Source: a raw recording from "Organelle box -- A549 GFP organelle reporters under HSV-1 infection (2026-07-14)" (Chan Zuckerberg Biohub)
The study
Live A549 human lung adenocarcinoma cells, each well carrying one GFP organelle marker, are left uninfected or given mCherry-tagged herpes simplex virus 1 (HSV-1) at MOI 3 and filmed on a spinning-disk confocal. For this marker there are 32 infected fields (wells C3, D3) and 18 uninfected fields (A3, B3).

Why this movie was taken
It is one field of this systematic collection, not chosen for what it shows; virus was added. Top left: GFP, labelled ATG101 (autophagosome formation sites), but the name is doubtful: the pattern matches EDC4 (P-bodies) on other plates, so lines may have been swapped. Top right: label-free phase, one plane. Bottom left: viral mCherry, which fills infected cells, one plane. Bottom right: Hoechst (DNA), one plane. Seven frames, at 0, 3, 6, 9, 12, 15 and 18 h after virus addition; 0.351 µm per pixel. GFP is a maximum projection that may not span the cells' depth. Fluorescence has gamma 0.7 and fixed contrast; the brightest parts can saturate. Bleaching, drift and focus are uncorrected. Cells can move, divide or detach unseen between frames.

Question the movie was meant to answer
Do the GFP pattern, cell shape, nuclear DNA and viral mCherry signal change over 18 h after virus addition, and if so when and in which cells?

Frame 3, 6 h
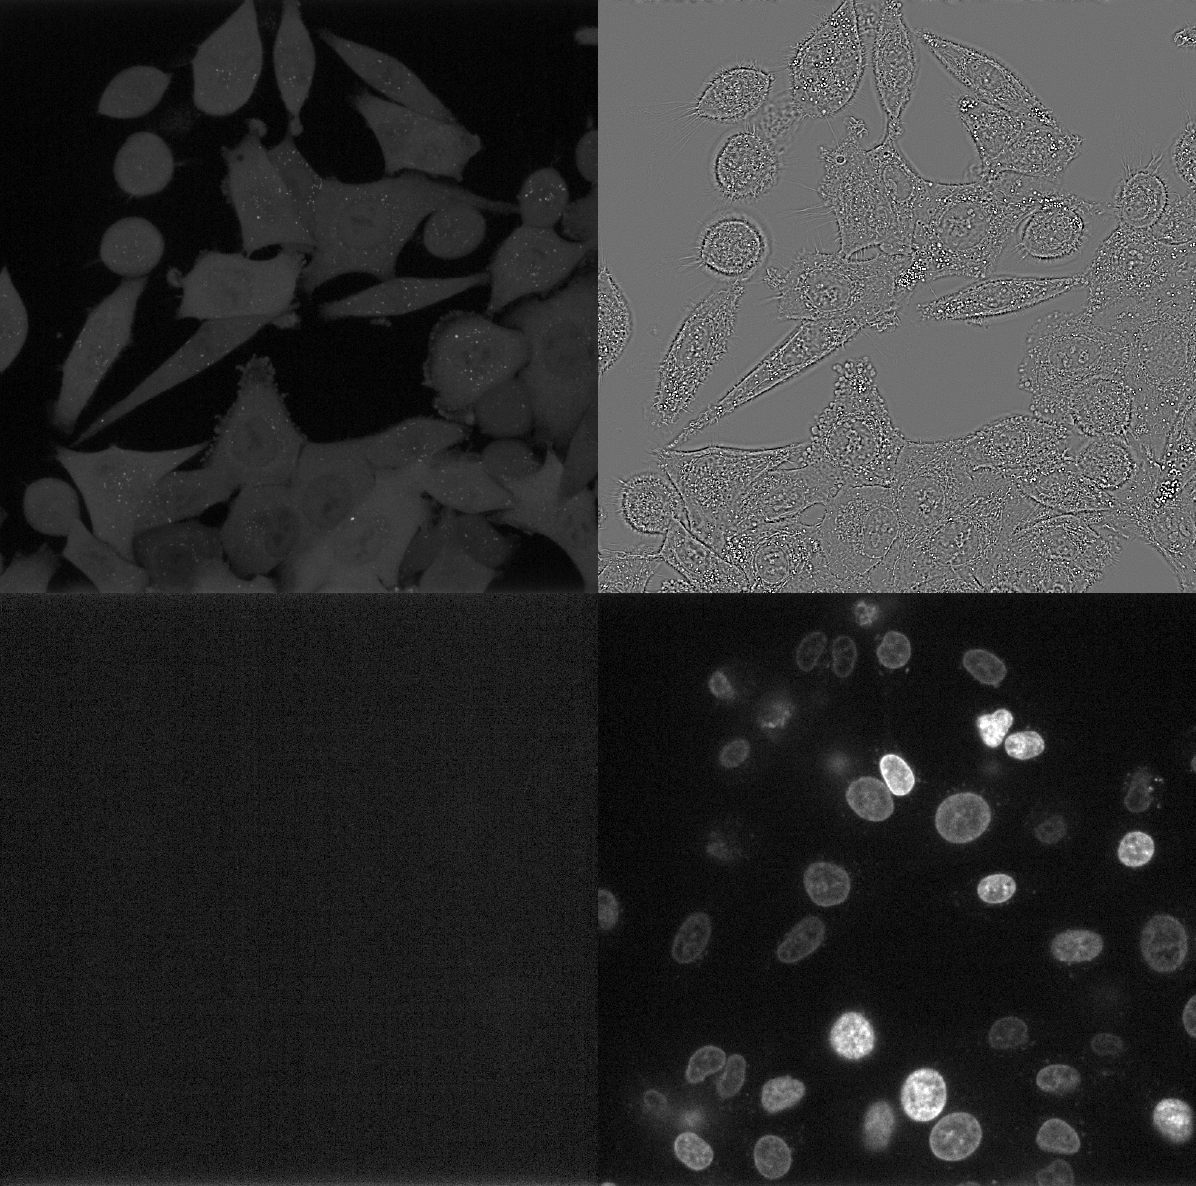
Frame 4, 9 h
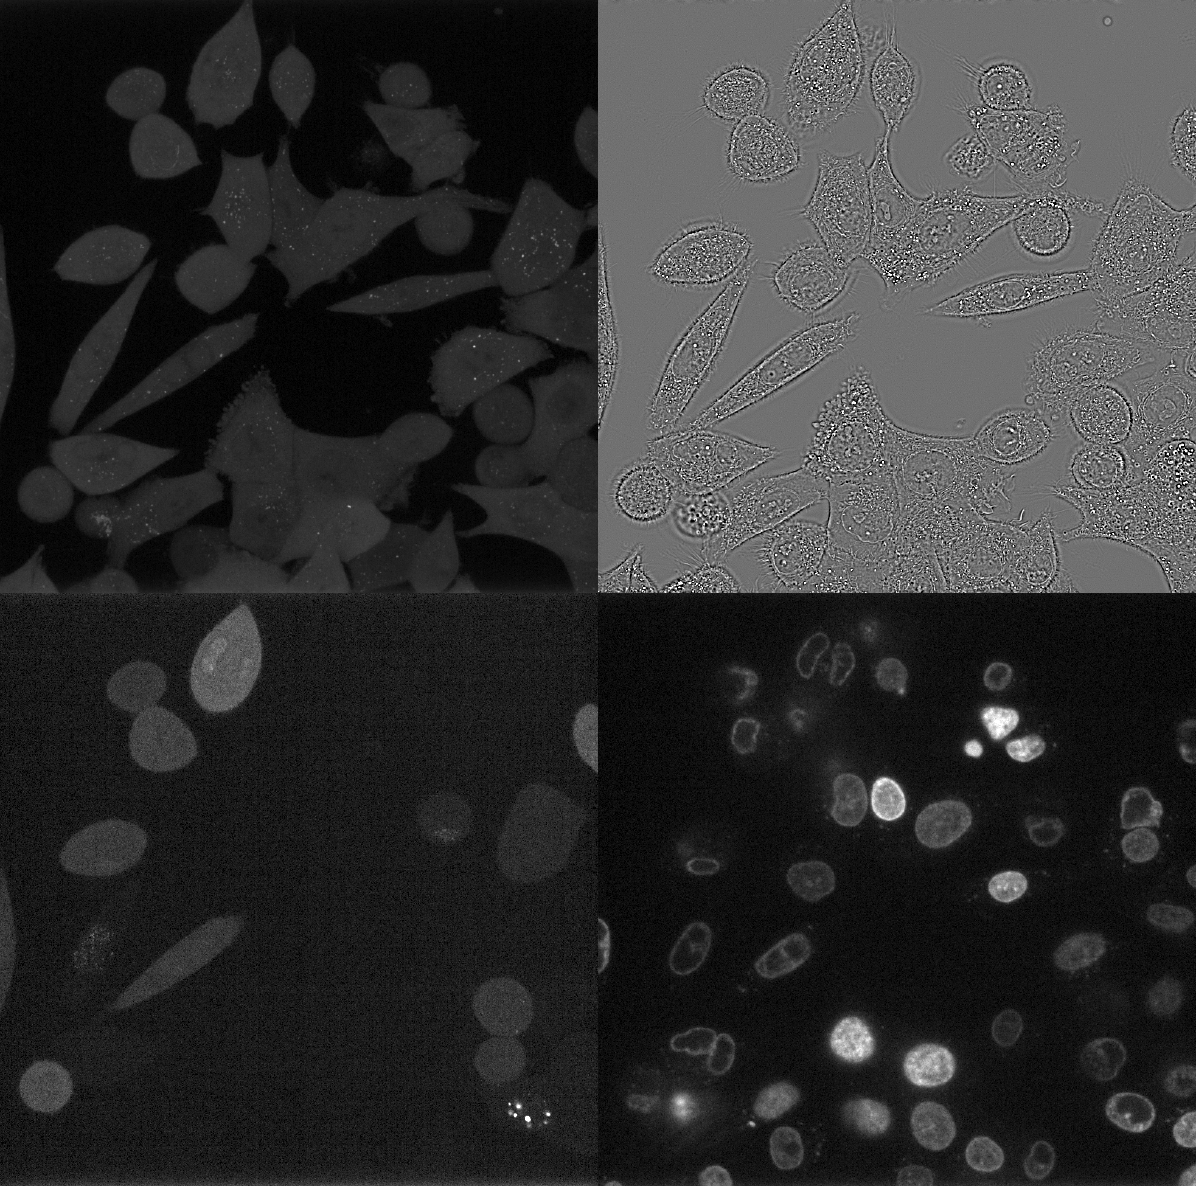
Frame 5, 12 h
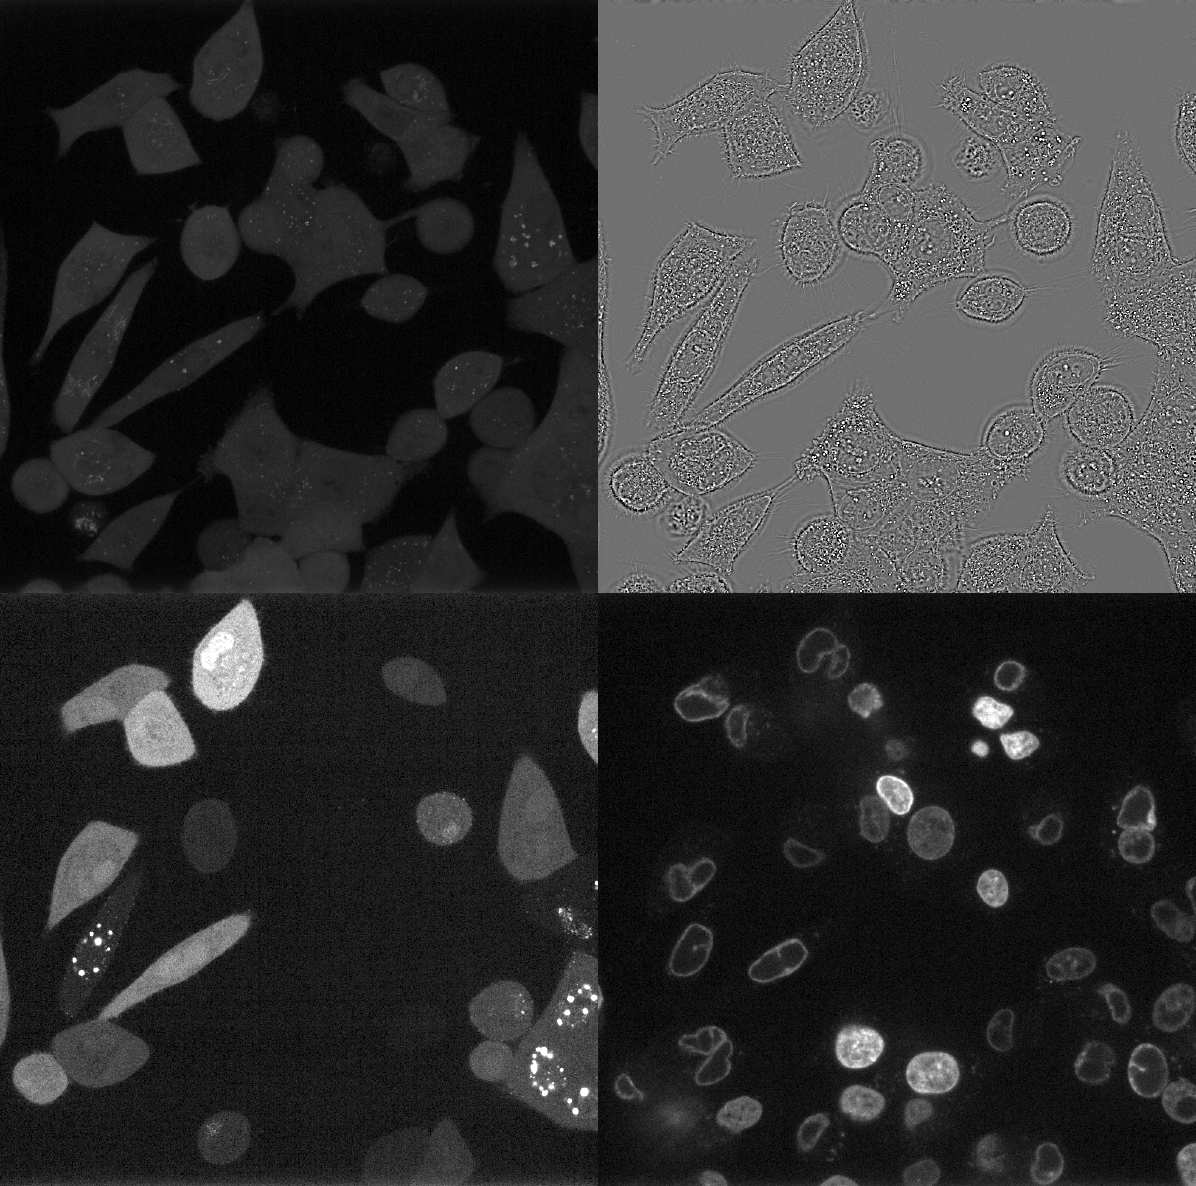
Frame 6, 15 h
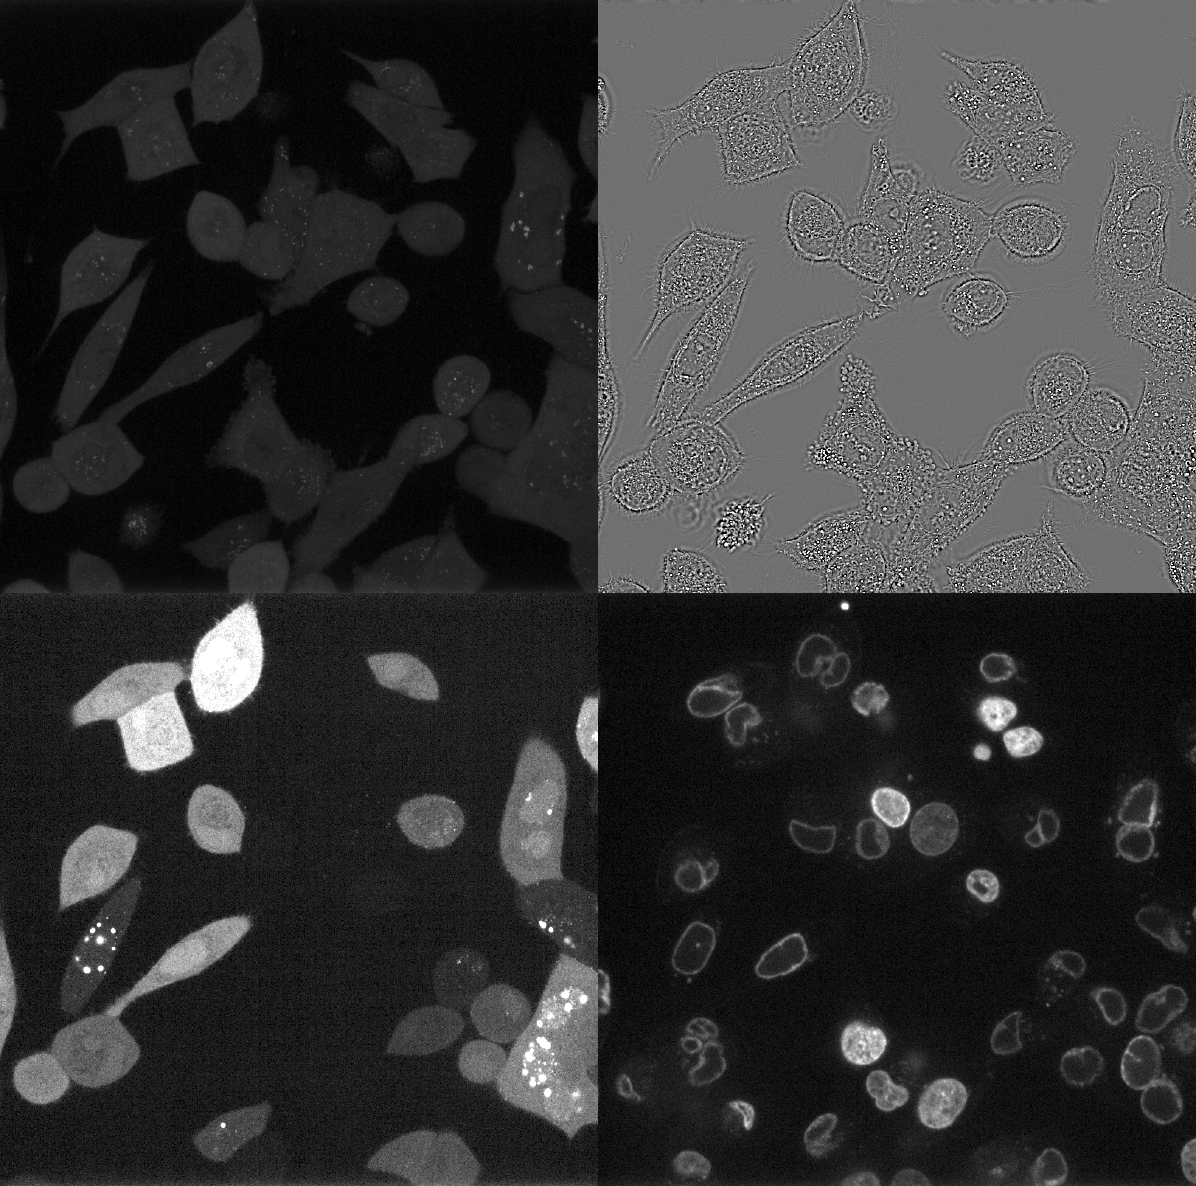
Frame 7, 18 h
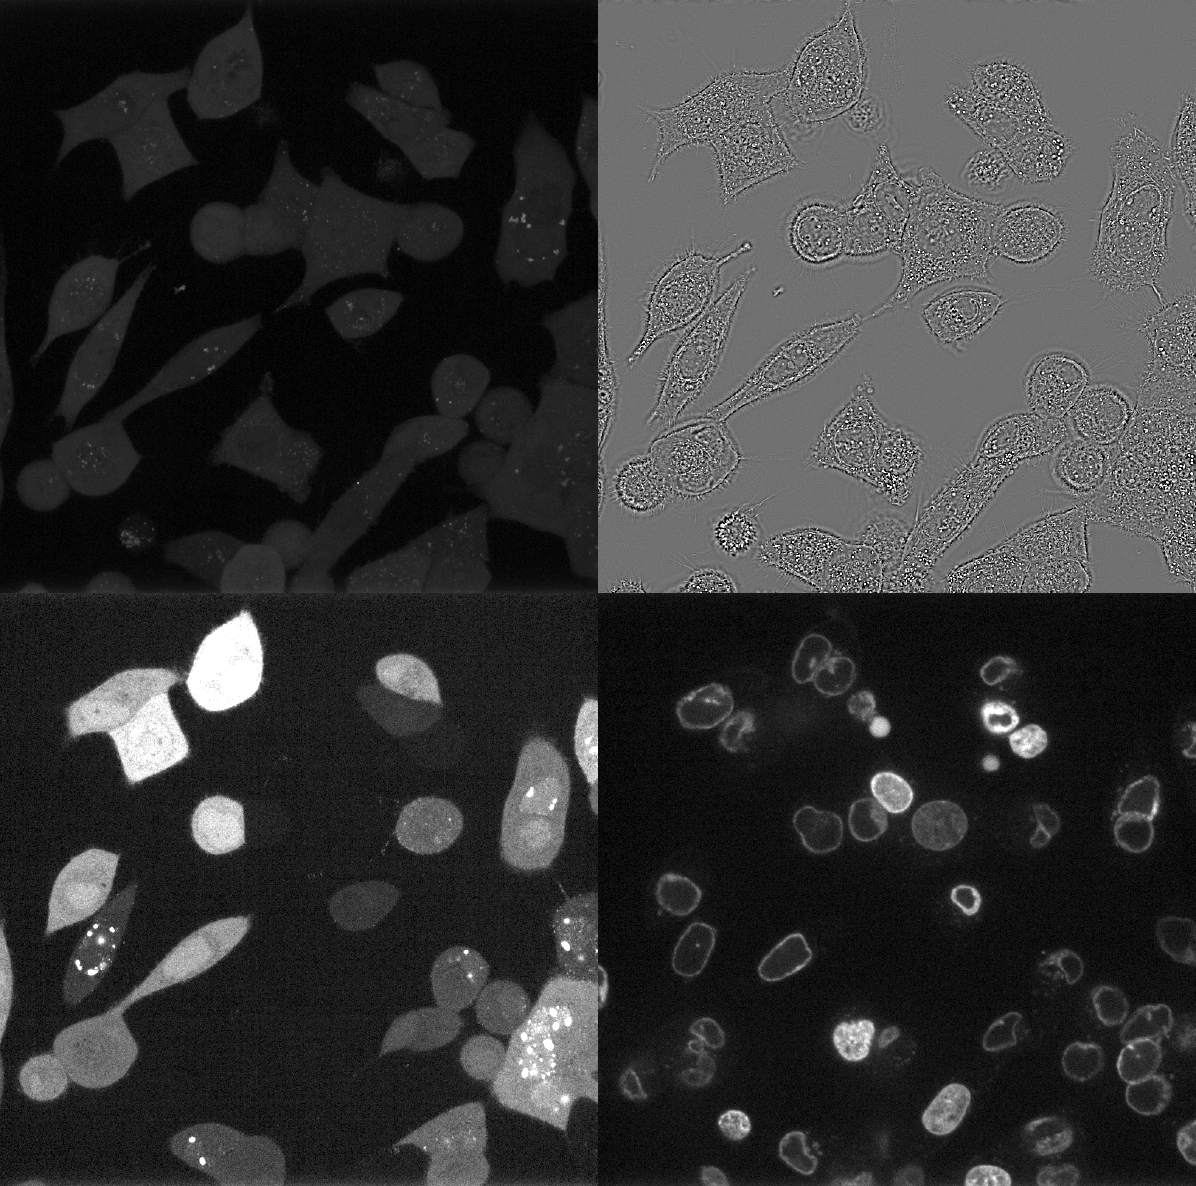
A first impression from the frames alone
Neighbouring cells of similar shape show opposite viral reporter patterns: nuclear foci with little diffuse signal versus diffuse filling. Seen: one spindle goes from faint nuclear grains at 9 h to intense foci by 12 h and keeps them to 18 h with little diffuse mCherry, while the adjacent spindle fills diffusely without comparable foci. Other cells show both patterns, and the tall cell becomes focal only after filling diffusely. The background describes mCherry as filling infected cells, so a foci-only state is not covered. Inference: the difference could reflect infection stage, an unbalanced or stalled late program, an aggregating fusion protein, or variant genomes in the stock.

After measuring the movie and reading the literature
Infected neighbours show spotted or filled viral signal
Two neighbouring infected cells show the red viral tag differently, one mostly as bright spots in the nucleus and one as an even fill, and a strict count found spots in 26 of 110 tracked red nuclei in four filmed fields; why is not known.

What could not be tested comes first: the construct is unnamed, mCherry has one plane, and the printout of my detector-sensitivity control was cut off. The cause is therefore inferred.

What is seen: two neighbouring spindle-shaped A549 cells display the viral mCherry differently. At 9 h one has fine nuclear grains; by 12 h these are roughly ten bright foci of 1-3 µm that last to 18 h. Its neighbour fills evenly. The focal cell's cytoplasm is 10% as bright as the neighbour's at 9 h and 25% at 18 h, so this is a strong bias and not a foci-only state. The foci saturate, so its total is a lower bound.

Across four infected fields from two wells, a strict detector found foci in 26 of 110 tracks, in 4 of 4 movies, and none in one uninfected movie. Other measures gave 19 of 112 nuclei and, with known false positives, 73 of 120 tracks. Fourteen of the 26 were focal at the first positive frame; twelve filled first, including the tall cell the first reader noted. Ten of 84 diffuse-only tracks peaked at 100-153 without foci, but 20 became too bright to judge. A simple amount threshold and one fixed order both fit poorly; neither is ruled out. Both spindle nuclei appear emptied, but their Hoechst core/rim ratios differ, so equal stage is not established.

GFP is not raised at foci in the nuclear core but is slightly raised at the rim; strong bleed-through is unlikely. Single-plane imaging and clipping could misclassify some cells but would not readily create persistent foci.

Nuclear foci are what fluorescent VP26 fusions make, often as aggregates (PMC3432071; PMC4664988), whereas unfused protein fills cells. The nearest result I opened mixed a VP26-mRFP virus with a dTomato-filling one and describes these two red patterns (PMC3116869). At about 40% I favour two kinds of red genome in the stock; at about 38%, one tagged protein that aggregates only in some cells. Late particle-like dots outside cells lay nearer focal cells than chance in only 3 of 6 frames, so they do not decide it. A plaque-purified stock would: one pattern per clone if genomes are mixed, both if cell state decides.

What is left as new is modest: in these four fields, 'mCherry fills infected cells' is incomplete, and mean mCherry may not measure infection uniformly. No source paper was found.

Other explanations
(1) One virus whose tagged structural protein aggregates or stays soluble depending on partners, expression or cell state (about 38%). For: FP-VP26 aggregation depends on tag, cell type and progression (PMC3432071); late foci and gradation. Against: a simple amount threshold fits poorly, with foci at medians of 4-12 in 6 tracks and none in 10 tracks peaking at 100-153.
(2) A shared order of stages, imperfectly sampled (about 12%). For: 12 of 26 focal after filling; the two spindle nuclei differ in Hoechst core/rim ratio. Against: 14 of 26 focal at first positive frame; the spindle pair keeps its difference from 9 to 18 h. Three-hour gaps can hide short states.
(3) Unbalanced or stalled late programme in the focal cell (about 5%). Not testable here; against: its nucleus empties and its mCherry keeps rising.
(4) Imaging or display (about 5%). mCherry is one plane, not a projection or average. That plane can miss foci and make a focal cell look diffuse, and a thin cytoplasm could look dim. Clipping hides foci in very bright cells and makes focal totals lower bounds. Gamma 0.7 compresses contrast and was inverted. None readily creates saturated nuclear foci seen in three or four successive frames and absent from the uninfected field. The GFP maximum projection only affects the bleed-through check.

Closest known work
Nearest: PMC3116869 (passages read): pseudorabies in neurons; a VP26-mRFP virus gives punctate nuclei then cytoplasmic puncta, a dTomato virus fills cells homogeneously. Same: the two red patterns. Differs: deliberate two-virus experiment, another virus, neurons. Left as new: only that both patterns, and mixtures, occur among cells given one nominal HSV-1 mCherry stock, followed over time.
PMC3432071 (passages read): FP-tagged VP26 of HSV-1 forms nuclear aggregates that often lack capsids and are not replication compartments. Differs: known constructs; no focal-versus-diffuse sibling cells in the passages read.
PMC4664988 (passages read): review; assemblons as dead-end aggregates, FP-VP26 attenuation, recombination and compensatory change. Differs: no such cell pair.
PMC5977239 (passages read): aggregates are a persistent problem of VP26 fusions and some constructs reverted to non-fluorescent virus. Differs: loss of fluorescence, not filling.
PMC7948757 (passages read): neighbouring HSV-1 cells differ in stage at MOI 3. Differs: ordered stages.

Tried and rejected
Two looser spot detectors counted noise and edges as foci; a check fired in the uninfected movie. They gave more focal cells (73 of 120 tracks, 60 of them focal at onset), so the focal fraction is uncertain. A check, a third measure, gave 19 of 112 in the last frames and called 1 nucleus positive in each of two uninfected frames. A check returned nothing. A check finds the visible spindle and gives zero in the uninfected movie, but is blind above a median of about 153. Dots-to-focal-cell proximity: above chance in 3 of 6 frames, inconclusive. Equal chromatin stage: supported by eye, not by the core/rim ratio, so withdrawn as an argument. One of the 18 h 'foci' in a check (325,73; 120 pixels) belongs to the neighbouring cell.

